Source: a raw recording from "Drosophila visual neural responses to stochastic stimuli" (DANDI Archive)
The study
The authors alter ion channel expression in single neuron types of the Drosophila motion-detection circuit and ask how the timing of excitatory and inhibitory inputs sets the speed tuning of motion detection. Mi1 is a medulla neuron that excites the direction-selective T4 cells.

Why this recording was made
It is one of many recordings of neurons in this circuit, collected to measure their responses to visual stimuli with and without altered channels. Here a living female fly expresses the bacterial sodium channel NaChBac in Mi1. Mi1 axons in the optic lobe are imaged by two-photon microscopy (930 nm) with GCaMP6f, brighter when calcium rises. There is one fluorescence panel. The clip is an excerpt (raw frames 3983-4762 of 11577), with 4 raw frames averaged per movie frame: 195 frames, about 0.31 s apart, 0 to 59.69 s, assuming 13 Hz imaging (the file also lists 3 Hz, taken to be an error). Averaging hides faster changes. Frames appear already motion-corrected, which can leave black margins and jumps; contrast is fixed, with slight smoothing. Scale and orientation are not recorded. Visual stimuli were used in the session, but what was shown during this clip is not stored. Horizontal stripes or uniform flicker are probably stray stimulus light. The clip was not chosen for its content and may be uneventful.

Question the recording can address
Does calcium fluorescence in the Mi1 axons change during this minute, and if so, where, when and how uniformly across the field?

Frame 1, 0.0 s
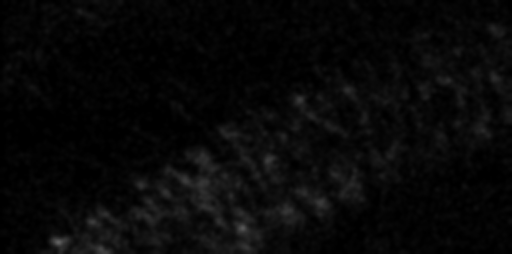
Mi1 neurons repeat across the fly's medulla, one per column, each serving one point of visual space. From other work, L1 inhibits Mi1 through glutamate-gated chloride channels, with GABA-mediated inhibition also needed for its ON response (PMC6845231), so brightening relieves inhibition and depolarizes Mi1. Calcium then enters its terminals, which release acetylcholine onto T4 dendrites in layer M10, where Mi1 is one of the two strongest inputs (PMC5435463). T4 compares this excitation with differently timed excitatory and inhibitory inputs to extract motion direction.

Here Mi1 also carries NaChBac, a bacterial sodium channel that inactivates 10 to 100 times more slowly than animal sodium channels. In other neurons it often gives plateaus longer than 0.1 s, yet in Kenyon cells it suppressed spiking and reduced odour-evoked calcium (PMC12487611). So it could amplify, prolong or weaken the excitation T4 receives. At 0.31 s per frame only the slower part of any response will be resolved.

At this moment the axons look quiet: GCaMP6f is dim throughout a slanting band of neuropil, with small spots that are probably terminal swellings and a few thin processes running across the band. The tissue on either side is nearly dark. The terminals are somewhat brighter toward the narrow end of the band, where the field cuts it off, than toward the broad end, but a single frame cannot tell higher calcium from more indicator or better focus. This frame serves as a provisional baseline, because the stimulus is unknown.

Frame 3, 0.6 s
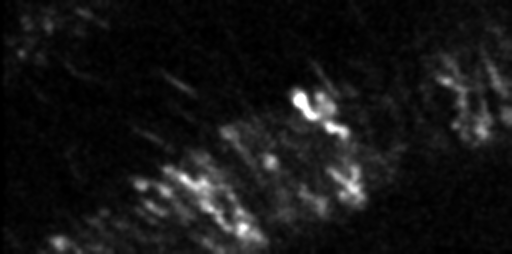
Separate Mi1 columns are now taking up calcium, within about half a second and not all together. By 0.3 s, GCaMP6f has risen in a cross-shaped fork at one margin, a group of branches toward the broad end of the band, and a few swellings at the narrow end. By 0.6 s, a kinked process at the opposite margin, where the shafts enter, has gone from near baseline to the brightest structure in view, about fivefold in one frame. A zigzag process in a block toward the narrow end has followed, while the narrow-end swelling that rose early has stopped rising. Terminals between them stay faint, so a whole-field focus shift or stray light is an unlikely cause.

Thin shafts and spots outside the band also brighten, probably Mi1 axons and arbors in other medulla layers, suggesting that calcium rises beyond the terminals.

The abrupt, patchy onset would suit NaChBac turning graded depolarizations into regenerative ones, column by column. A spatially patterned stimulus could also produce it, and this clip has no control.

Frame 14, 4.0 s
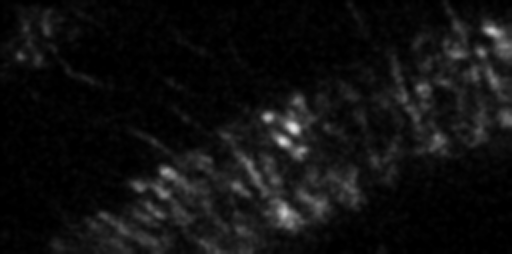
Mi1 columns are firing brief calcium transients that recover and recur, with different columns taking turns. The kinked process falls to a faint trace by 1.8 s, rises again at 2.5 s, peaks near 2.8 s and is fading by 3.4 s. It keeps its outline as it dims, which fits calcium clearance better than loss of focus. Beside it, toward the narrow end, a beaded diagonal process with a large marginal swelling lights up at 0.9 s, clears, and responds again at 3.7 s.

Near 2.8 s the zigzag process and the cross-shaped fork are bright with the kinked one, as at 0.6 s. Separate columns recruited together twice probably share visual drive, though intrinsic rhythms could coincide. Between these peaks other terminals light up, including a swelling near the narrow end at 1.2 s. By 4.0 s, a new cluster of swellings beside the kinked process and terminals toward the broad end are active.

The zigzag process's second response is weaker and the kinked one passes through intermediate levels, so the rises are graded. NaChBac might sharpen or prolong these events, but GCaMP6f decay and averaging hide the voltage time course.

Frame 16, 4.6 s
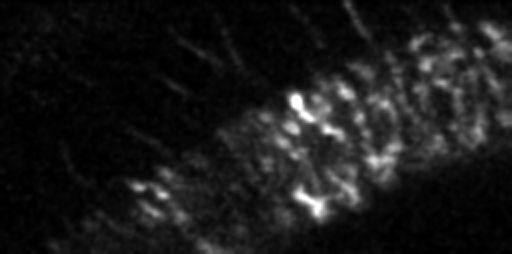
A neighbouring block of Mi1 columns has now been recruited nearly together, the broadest activation so far. By 4.3 s, GCaMP6f jumps in the kinked process at the shaft-entry margin and in forked terminals at the opposite margin, all faint at 4.0 s. Both margins rise within one frame, and at 4.6 s a faint thread runs between them, so calcium probably enters several levels of the same axons rather than one terminal.

The columns still keep their own timing. The cross-shaped fork is already fading at 4.6 s, while the stubby fork beside it and terminals farther toward the broad end keep rising. This could be a stimulus edge crossing neighbouring points of visual space, but a cluster far off toward the narrow end dips and rebounds, so it is not a clean travelling wave.

Shared visual drive therefore looks likely. NaChBac could boost each column's response, but these frames cannot separate its effect from strong input.

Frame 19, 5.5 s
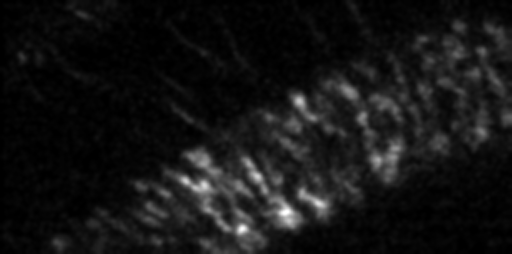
The Mi1 columns have swapped roles: a previously quiet block is now taking up calcium while the active groups on either side of it recover. The terminals in this gap are still near baseline at 4.9 s. By 5.2 s, GCaMP6f has risen across many of them, and by 5.5 s their beaded processes and swellings near the far margin are the brightest in the band. Thin shafts leading toward this block brighten too, so calcium probably rises along the axons as well as in their terminals.

The mid-band forks and the swellings on the opposite margin fade more gradually, as expected when entry slows and calcium is cleared. Some outlines also change at 5.2 s, so slight tissue movement may contribute, but opposite changes in neighbouring columns argue against it as the main cause.

Because the gap fills between two active groups, a spatial pattern of local brightening and dimming fits better than one edge sweeping past. NaChBac's share remains unresolved.

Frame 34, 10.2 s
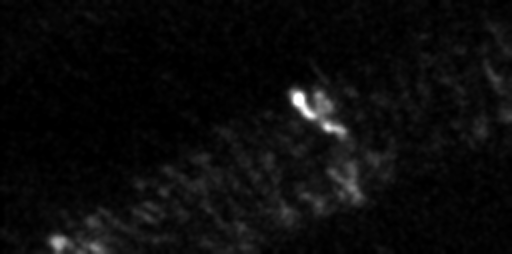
Mi1 columns are re-forming overlapping active groups and clearing their calcium between bouts. The block that led at 5.5 s, the diagonal and zigzag processes, subsides, returns at 7.7 s together with the kinked process, and is near baseline by 8.6 s. At 9.2 s it brightens again through the same terminals, with its incoming shafts. By 10.2 s, GCaMP6f there has collapsed, while the kinked process and swellings at the narrow end are bright, a pairing also seen at 6.2 s.

The two groups do not strictly alternate: both are low at 8.6 s, and at 7.7 s the kinked process and the diagonal block peak together while the distant swellings stay dim. In between, a spot and a thin process at the shaft-entry margin brighten on their own at 8.3 s. Recurring but flexible groupings suggest patterned visual input, perhaps sharpened by surround inhibition reported for medulla neurons, rather than fixed coupling; intrinsic rhythms remain possible.

The block's near-complete loss of signal within about a second argues against NaChBac holding these axons in multi-second calcium plateaus. Briefer amplification or prolongation remains possible, since GCaMP6f decay would blur it.

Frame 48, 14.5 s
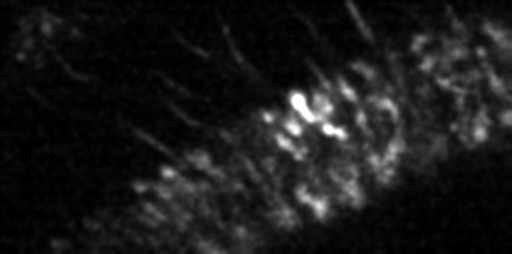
Mi1 columns pass from a quiet spell into one of the broadest activations so far, though still not in unison. Calcium falls in the kinked process and is low across the band by 10.8 s, then returns in turns. At 11.1 s the kinked process, the diagonal process and branches toward the broad end jump together, and all are fading by 11.7 s. The cross-shaped fork leads at 12.3 s, the kinked process rises again at 13.2 s, and the diagonal process at 13.8 s. By 14.5 s GCaMP6f is high in the kinked process, the swellings beside it and terminals toward the broad end, while the diagonal process has dropped back.

Many thin shafts outside the band brighten too, so calcium probably rises along many axons together. Slight axial movement could expose some of them, but the kinked process keeps its outline.

A shared brightening over many points of visual space would suit this ON-responsive cell; a change in the fly's arousal state could also raise gain. The narrow-end swellings stay low this time, so their pairing with the kinked process is not obligatory, again favouring flexible input over fixed coupling.

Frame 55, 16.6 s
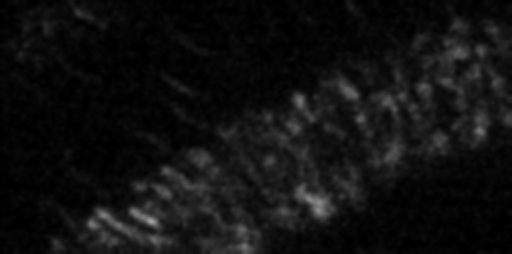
Calcium activity now shifts along the row of Mi1 columns, away from the kinked process and toward the narrow end. As that process and its neighbours decline, GCaMP6f peaks at 15.4 s in the diagonal process and the swelling at its margin. It then rises in the zigzag process by 16.0 s and in parallel processes farther on by 16.3 s. In this retinotopic tissue, a moving bright feature could recruit columns in that order. The sequence is imperfect: the broad end rises at 14.8 s, some narrow-end terminals at 15.1 s, and the stubby fork left behind re-brightens by 16.0 s. Patterned drive with several local features is therefore also possible.

Columns also recover at different speeds. The diagonal process loses most of its signal within 0.6 s, while the kinked one fades over about 2 s. Continued input, a larger calcium load or NaChBac-prolonged entry could explain the slow decline. By 16.6 s nearly all terminals dim together, so a slight focus shift may add to recovery.

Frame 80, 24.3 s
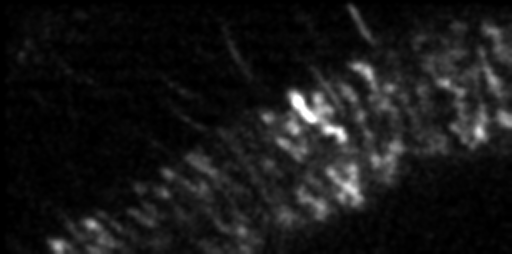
Mi1 columns hand activity from one to another, fall into a near-silent state shared across the band, then rebuild it. By 17.8 s the kinked and diagonal processes are bright together. By 19.1 s both have dimmed and the zigzag process toward the narrow end, which peaked at 18.8 s, is the most active, a second shift in that direction. At 19.7 s the diagonal process returns strongly, with parallel processes at the narrow end. At 20.3 s most of the band is low; at 20.9 s the kinked process and a narrow-end swelling are bright almost alone; and at 21.5 s GCaMP6f reaches its lowest level of the clip so far. A darker scene, restoring L1 inhibition, could quiet many columns at once.

The diagonal process, the cross-shaped fork and the broad end recover by 21.8 s. Activity broadens by 23.1 s, then becomes uneven: at 24.3 s the kinked process is the brightest, while the diagonal one is nearly back to baseline. Their pairing therefore depends on input or network state.

After 17.8 s the kinked process clears within about 1.3 s, faster than its earlier 2 s decline, so that slowness probably reflected continued input or calcium load rather than a fixed NaChBac effect.

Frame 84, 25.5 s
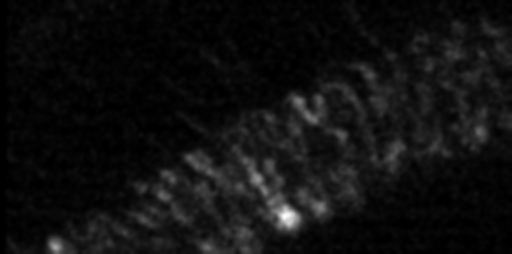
One Mi1 column now takes up calcium while most of the band recovers, so a column can respond without its neighbours. At 24.6 s, as the kinked process starts to fade, the stubby fork on the opposite margin and a swelling toward the narrow end, with its incoming shaft, brighten. By 24.9 s activity has spread through the block around that swelling, and by 25.2 s calcium is falling nearly everywhere. Then, between 25.2 and 25.5 s, GCaMP6f jumps more than threefold in the diagonal process's marginal swelling and more than doubles along its shaft; a swelling at the narrow end rises modestly. Signal along this length suggests calcium entry at several sites of one axon.

A small bright feature in that column's part of visual space could cause this, as could a regenerative event supported by NaChBac; the frames cannot separate them. The abrupt rise against the kinked process's fade over about 1.2 s fits fast entry and slower clearance. Neighbours dim but keep their outlines, arguing against focus loss as the main cause.

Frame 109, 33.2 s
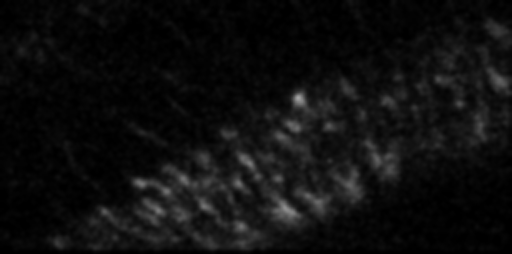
Mi1 columns alternate between local bouts and short lulls, then enter another broad activation that ends unevenly. The diagonal process peaks at 25.8 s, the zigzag block follows at 26.2 s and the cross-shaped fork at 26.5 s, so the fork still leads as the rest clears at 26.8 s. By 28.0 s most of the band is quiet. At 28.3 s GCaMP6f jumps about fivefold in the kinked process and fourfold in the fork while nearly everything else stays dim; the diagonal process answers at 28.9 s, a terminal at the broad end at 29.5 s, and the kinked process and fork again at 29.8 s. These scattered leaders fit local features in visual space better than a wave passing between neighbours.

Around 31.7 s the diagonal and kinked processes, the fork and the broad end are bright, with shafts outside the band. Shared ON drive or higher gain could do this. From 28.3 s the kinked process appears as separate dots rather than a continuous line, so the tissue has probably shifted slightly in depth.

After another bout of the kinked process and fork at 32.6 s, both dim by 33.2 s while the zigzag block, up at 32.9 s, remains partly active. Recovery is therefore column-specific, so a cell-wide NaChBac decay time alone cannot set it; continuing input probably matters.

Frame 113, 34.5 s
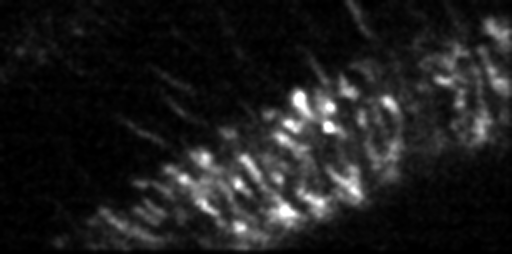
Mi1 columns move from sparse, local activity into the strongest and most synchronous calcium rise so far. By 33.5 s most of the band has dimmed, leaving the cross-shaped fork and the diagonal process in the lead. At 33.8 s parallel branches toward the narrow end and a terminal at the broad end are active, and much of the band is still low at 34.2 s. By 34.5 s, within one frame, GCaMP6f jumps in the kinked process, its neighbouring swellings, the diagonal process and the marginal terminals, along with shafts outside the band.

A shared ON input relieving L1 inhibition would recruit many columns this quickly, and NaChBac could steepen each one's rise; an arousal-related gain change is also possible. Some outlines differ at 33.8 to 34.2 s, so axial movement may exaggerate the low and the jump. Yet many structures are far brighter than at 33.2 s in matching outline, supporting a real rise.

The branches and a swelling that were active at 34.2 s dim as the others rise, so even this event spares some columns.

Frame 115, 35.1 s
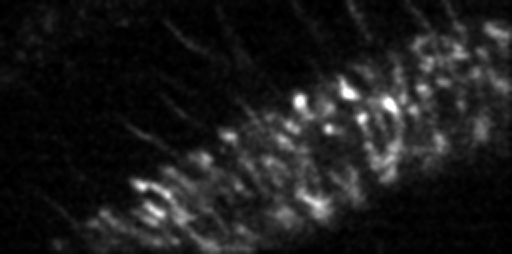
The broad Mi1 activation breaks up within one frame, and calcium entry passes to columns on both sides of the block that led it. By 34.8 s GCaMP6f has fallen sharply in the diagonal process and its marginal swelling, while a large V-shaped terminal beyond the kinked process, toward the broad end, rises along both arms. By 35.1 s the lower part of that terminal has halved, and parallel branches toward the narrow end jump from faint to among the brightest, with a marginal swelling between them and the kinked process also rising. The kinked process itself is slowly declining.

Staggered recruitment on both flanks suits spatially structured drive, or surround inhibition lifting as the centre quiets, better than a single edge moving one way. The centre's rapid loss suggests that calcium entry dropped abruptly there, with no multi-frame plateau that might be credited to NaChBac.

Mid-band outlines persist as they dim, supporting real recovery. At the broad end, however, the visible terminals and shafts change, so axial movement may contribute there.

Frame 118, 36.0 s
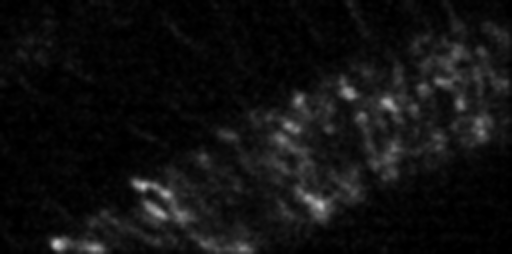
Most Mi1 columns are now clearing calcium together, while activity survives toward the narrow end and one column there starts a new response. From 35.1 s GCaMP6f falls in the V-shaped terminal, the kinked process and nearby marginal swellings, steeply at first and then more slowly in the kinked process. That decelerating decline, in structures that keep their outlines, is what clearance would produce once entry drops. The shafts outside the band fade too, so the recovery probably extends along the axons.

The columns again differ: a small marginal swelling is almost gone by 36.0 s and the kinked process has lost more than half its signal, whereas the swellings beside it dim by only about a quarter. The parallel branches dip but stay bright, probably through continued input. At the narrow end, a swelling still faint at 35.7 s jumps with its adjoining process by 36.0 s. It was already faintly visible, so new entry is likelier than tissue shifting into view.

The centre quiets without a matching rise at the broad end, weakening the idea of lifted surround inhibition and favouring local drive. A NaChBac-supported regenerative onset could look the same.

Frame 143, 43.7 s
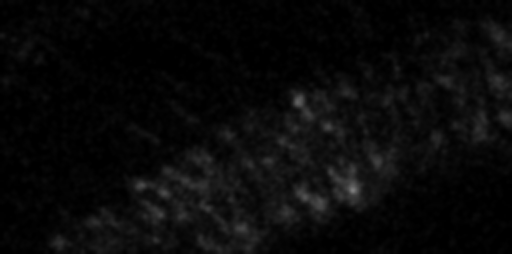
Mi1 columns complete a series of local bouts separated by shared quiet spells. By 37.2 s the narrow-end swelling has faded and the block next to the parallel branches is active along with its incoming shafts, as is part of the broad end. At 37.5 to 37.8 s the kinked and diagonal processes are bright together. GCaMP6f then falls, and at 39.4 s the zigzag process lights up almost alone, fading to a trace by the low at 40.0 s. Its visible outline there is therefore the tail of a finished response.

The next bout passes through many columns: a narrow-end swelling at 40.3 s, the diagonal and kinked processes at 40.6 s, the zigzag process and cross-shaped fork at 41.2 s, and the kinked process with shafts at 41.5 s. The diagonal process returns at 42.2 s, the kinked at 42.8 s and the zigzag at 43.1 s. The order runs both ways along the band, so the columns have no fixed direction of spread; changing visual drive would explain that better than fixed coupling.

By 43.7 s nearly all have recovered. The fork and a swelling keep their outlines, so calcium clearance is likelier than focus loss, and no multi-second plateau appears that would point to NaChBac.

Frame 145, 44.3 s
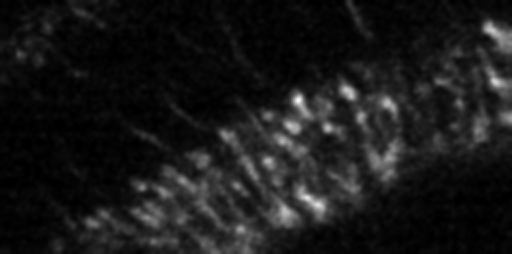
One Mi1 column takes up calcium almost alone, then most of the band joins as that column's own calcium falls. At 44.0 s GCaMP6f jumps more than threefold in the kinked process, with a smaller rise in the cross-shaped fork at the opposite margin. A thin shaft leading in from outside the band also brightens, so entry probably spans several parts of one axon.

By 44.3 s terminals at both ends of the band rise within one frame, doubling the field's mean signal, along with many shafts and a patch outside it, while the kinked process and the fork dim. Near and far columns rising together fit shared ON drive or a gain change better than spread from the leader, which was probably driven by a local feature, or by a NaChBac-supported regenerative event.

Slight axial movement may expose some shafts, but the kinked process keeps its outline as it dims. Its quick decline suggests calcium entry dropped sharply there, again without a plateau.

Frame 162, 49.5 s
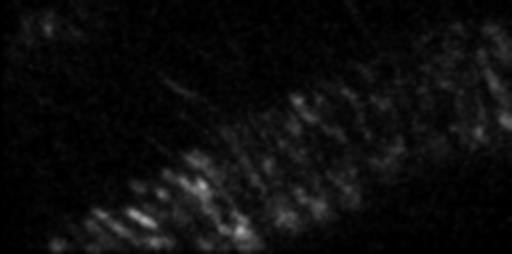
Mi1 columns reach the strongest activation of the clip so far, then return to local bouts passed among neighbouring columns. At 44.6 s GCaMP6f is high in most terminals from end to end and in the shafts outside the band. The kinked process peaks again at 45.2 s, and by 46.2 s most of the band has dimmed. At 46.8 s the diagonal process lights up with its marginal swelling and two smaller spots beside it, and the zigzag process follows at 47.1 s. By 47.7 s the kinked process is very bright and the diagonal one almost dark. The diagonal set is back by 48.3 s, while the kinked process is still bright, and the zigzag process and cross-shaped fork follow at 48.9 s. Each set brightens as a unit, suggesting that it belongs to one axon, or to closely matched axons.

Opposite changes, with outlines preserved, argue against focus drift as the main cause. Changing local contrast, perhaps sharpened by surround antagonism, would explain these exchanges; NaChBac-supported rhythms remain possible. The overlap at 48.3 s makes strict mutual suppression unlikely.

By 49.5 s the kinked and diagonal groups have largely cleared their calcium, and activity has moved to the parallel branches and the zigzag process's block toward the narrow end.

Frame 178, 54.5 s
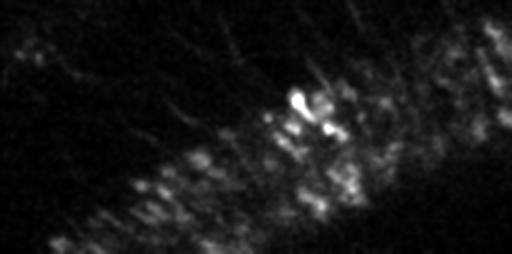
One Mi1 column, that of the kinked process, takes up calcium in three bouts, each with different partners. After a narrow-end swelling lights up at 49.8 s, the kinked process brightens at 50.2 s together with the diagonal process and terminals at both ends of the band, again weakening mutual suppression. Both dim by 51.1 s, when the cross-shaped fork on the opposite margin is prominent. From 51.7 s GCaMP6f is strong along the kinked process and a side arm while most of the band is low; its bulb stays high for about 1.5 s, to 52.9 s, as the side arm fades.

By 52.9 s the block toward the narrow end and the fork have joined, and by 53.5 s nearly all columns are low. At 53.8 s many columns on both sides jump within one frame, with shafts outside the band, while the kinked process stays dim. At 54.5 s it is brighter than in its earlier bouts, and swellings beside it that stayed dark at 52.0 s are now active; these probably belong to other axons. The diagonal process stays quiet.

Local features plus intermittent shared drive would explain this. The side arm's changed shape hints at slight axial movement. The long middle bout could be repeated input or NaChBac-prolonged entry; the lows around it argue only against longer plateaus.

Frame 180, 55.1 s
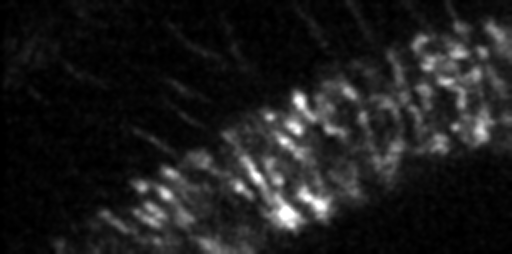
Calcium entry now passes from the kinked process's column to the diagonal process's column while much of the broad end joins in. At 54.8 s the kinked process is fading, and the diagonal process, its marginal swelling and the broad end are starting to rise. By 55.1 s GCaMP6f has jumped along the diagonal process, in its swelling and in two small spots beside it. These parts have risen together in nearly all of the diagonal process's transients since 0.9 s, which makes one axon, or tightly matched axons, the likeliest reading. Its gradual start and steep finish could reflect building drive or NaChBac-supported amplification.

Swellings beside the kinked process stay bright as it dims, supporting their assignment to other axons. The cross-shaped fork on the opposite margin loses nearly half of its signal, so this is not a uniform gain increase; shared ON drive with local differences fits better. Several shafts outside the band brighten too, suggesting entry along the axons. At the broad end, outlines change as new looped terminals appear, so axial movement may exaggerate the rise there.

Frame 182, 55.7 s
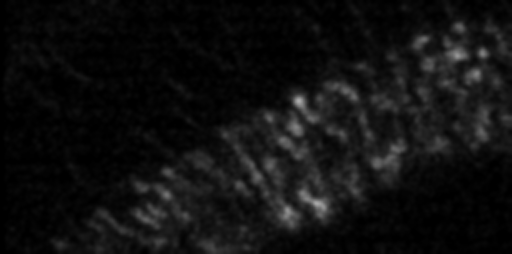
Most Mi1 columns now stop taking up calcium and recover together, ending the broad activation within about 0.6 s. The diagonal process's column leads: by 55.4 s GCaMP6f has dropped sharply along the process, in its marginal swelling and in the small spots beside it. This matching decline again suggests one axon or matched axons. The shafts outside the band fade at the same time, so recovery probably extends along the axons.

Other columns lag. The neighbouring marginal swellings and the broad end lose most of their signal only by 55.7 s, while a V-shaped terminal between them rises modestly at 55.4 s before easing. A shared loss of ON drive, restoring L1 inhibition, with local differences in timing would explain this; a fall in gain is also possible.

Slight blur at 55.4 s may exaggerate the first drop, but many outlines persist at 55.7 s. A decline this quick suggests that calcium entry largely ceased. Whether NaChBac briefly outlasted the drive cannot be told, because the drive is unknown.

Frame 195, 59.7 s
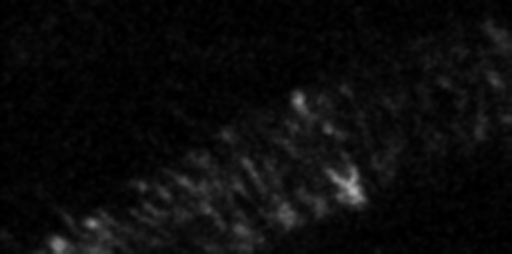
Mi1 columns regain calcium soon after the shared recovery, then repeat the handover from the kinked process's column to the diagonal one's. By 56.3 s arched terminals beside the kinked process, the process itself, the cross-shaped fork and the block toward the narrow end are bright, so 55.7 s was only a brief pause. After a common low at 57.8 s, the kinked process and side arm peak at 58.5 s.

By 59.1 s GCaMP6f has jumped in the diagonal process, its swelling and its small spots, along with the zigzag block toward the narrow end, while the broad end fades and the kinked process is still declining. The diagonal set again responds as a unit, supporting one axon or matched axons. By 59.7 s it has nearly cleared, and the fork leads with swellings at the narrow end as most columns dim.

The handover is not a rule: over the minute the diagonal process peaks before the kinked one almost as often as after it. Local visual features plus shared drive remain the likeliest cause. The clip ends showing repeated, column-specific transients that mostly last under a second; NaChBac's contribution cannot be judged without unaltered control flies under a known stimulus.

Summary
Mi1 neurons relay visual signals column by column. From other work, brightening relieves L1's inhibition, Mi1 depolarizes, calcium enters its terminals, and acetylcholine excites T4. Here Mi1 also carries NaChBac, which could amplify or prolong depolarization, or weaken responses as it did in Kenyon cells (PMC12487611).

The axons begin quiet at 0.0 s, and by 0.6 s separate columns take up calcium. Throughout the minute they produce recurring transients, about 30 each in the kinked and diagonal processes, usually rising within a frame or two and typically about 0.65 s wide at half height. Some events are local: the kinked process and a narrow-end swelling at 10.2 s, the kinked process at 20.9 s, the diagonal process at 25.5 s, the zigzag process at 39.4 s. Others recruit much of the band, often with shafts outside it, at 4.6, 14.5, 34.5, 44.6 and 55.1 s; 44.6 s is the strongest. Shared lows come near 10.5, 21.5, 28.0, 40.0 and 43.7 s. Local visual features plus shared ON drive or changing gain could explain this mixture, but the stimulus is unknown.

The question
Calcium fluorescence clearly changes, repeatedly and unevenly. Over four fifths of the structures followed are active at 34.5, 44.6 and 55.1 s, few at 10.2 s, and a fork leads at 59.7 s among mostly dim neighbours. Changes occur in beaded processes, marginal swellings and forks along the whole band, and during broad events in thin shafts outside it. No direction of spread is consistent, and no steady rhythm appears in the main processes. Background far from the band hardly changes, so stray light is not the cause. Opposite changes in neighbouring columns, with outlines kept, argue against focus drift as the main cause, though the kinked process breaks into dots from about 28 to 38 s, so a slight shift in depth probably altered which parts are seen. The movie answers where, when and how uniformly, at 0.31 s resolution. It cannot reveal the cause or NaChBac's effect.

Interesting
First, the diagonal process, its marginal swelling and two small spots rise and fall together in nearly all of about 28 transients, while the kinked process nearby follows its own time course. They probably belong to one axon or to tightly matched axons (fairly sure). Sparse labelling and volumetric imaging could trace them.

Second, the kinked and diagonal processes' columns sometimes exchange activity, as at 46.8 to 47.7 s and 54.5 to 55.1 s, yet they also peak together at 7.7, 11.1 and 17.8 s, and neither reliably leads. Over the minute they are bright together slightly more often than chance would give. This fits changing local contrast on top of shared drive rather than fixed suppression (moderately sure). Mapped spots, uniform grey and darkness, in NaChBac and unaltered flies, would separate visual drive from intrinsic rhythms.

Third, shafts follow the band's overall brightness closely, so calcium probably enters along axons, perhaps through voltage spreading between layers (moderately sure, given possible movement). A calcium-insensitive reference label would test movement.

Fourth, transients were wider in two recordings with extra slowpoke channel (about 0.9 and 1.2 s) than here or in two other NaChBac flies (about 0.65 to 0.85 s). Unknown stimuli, differing signal quality and no unaltered fly mean this cannot be credited to the channels (low confidence). Faster voltage imaging under one stimulus, with and without NaChBac, would test it.

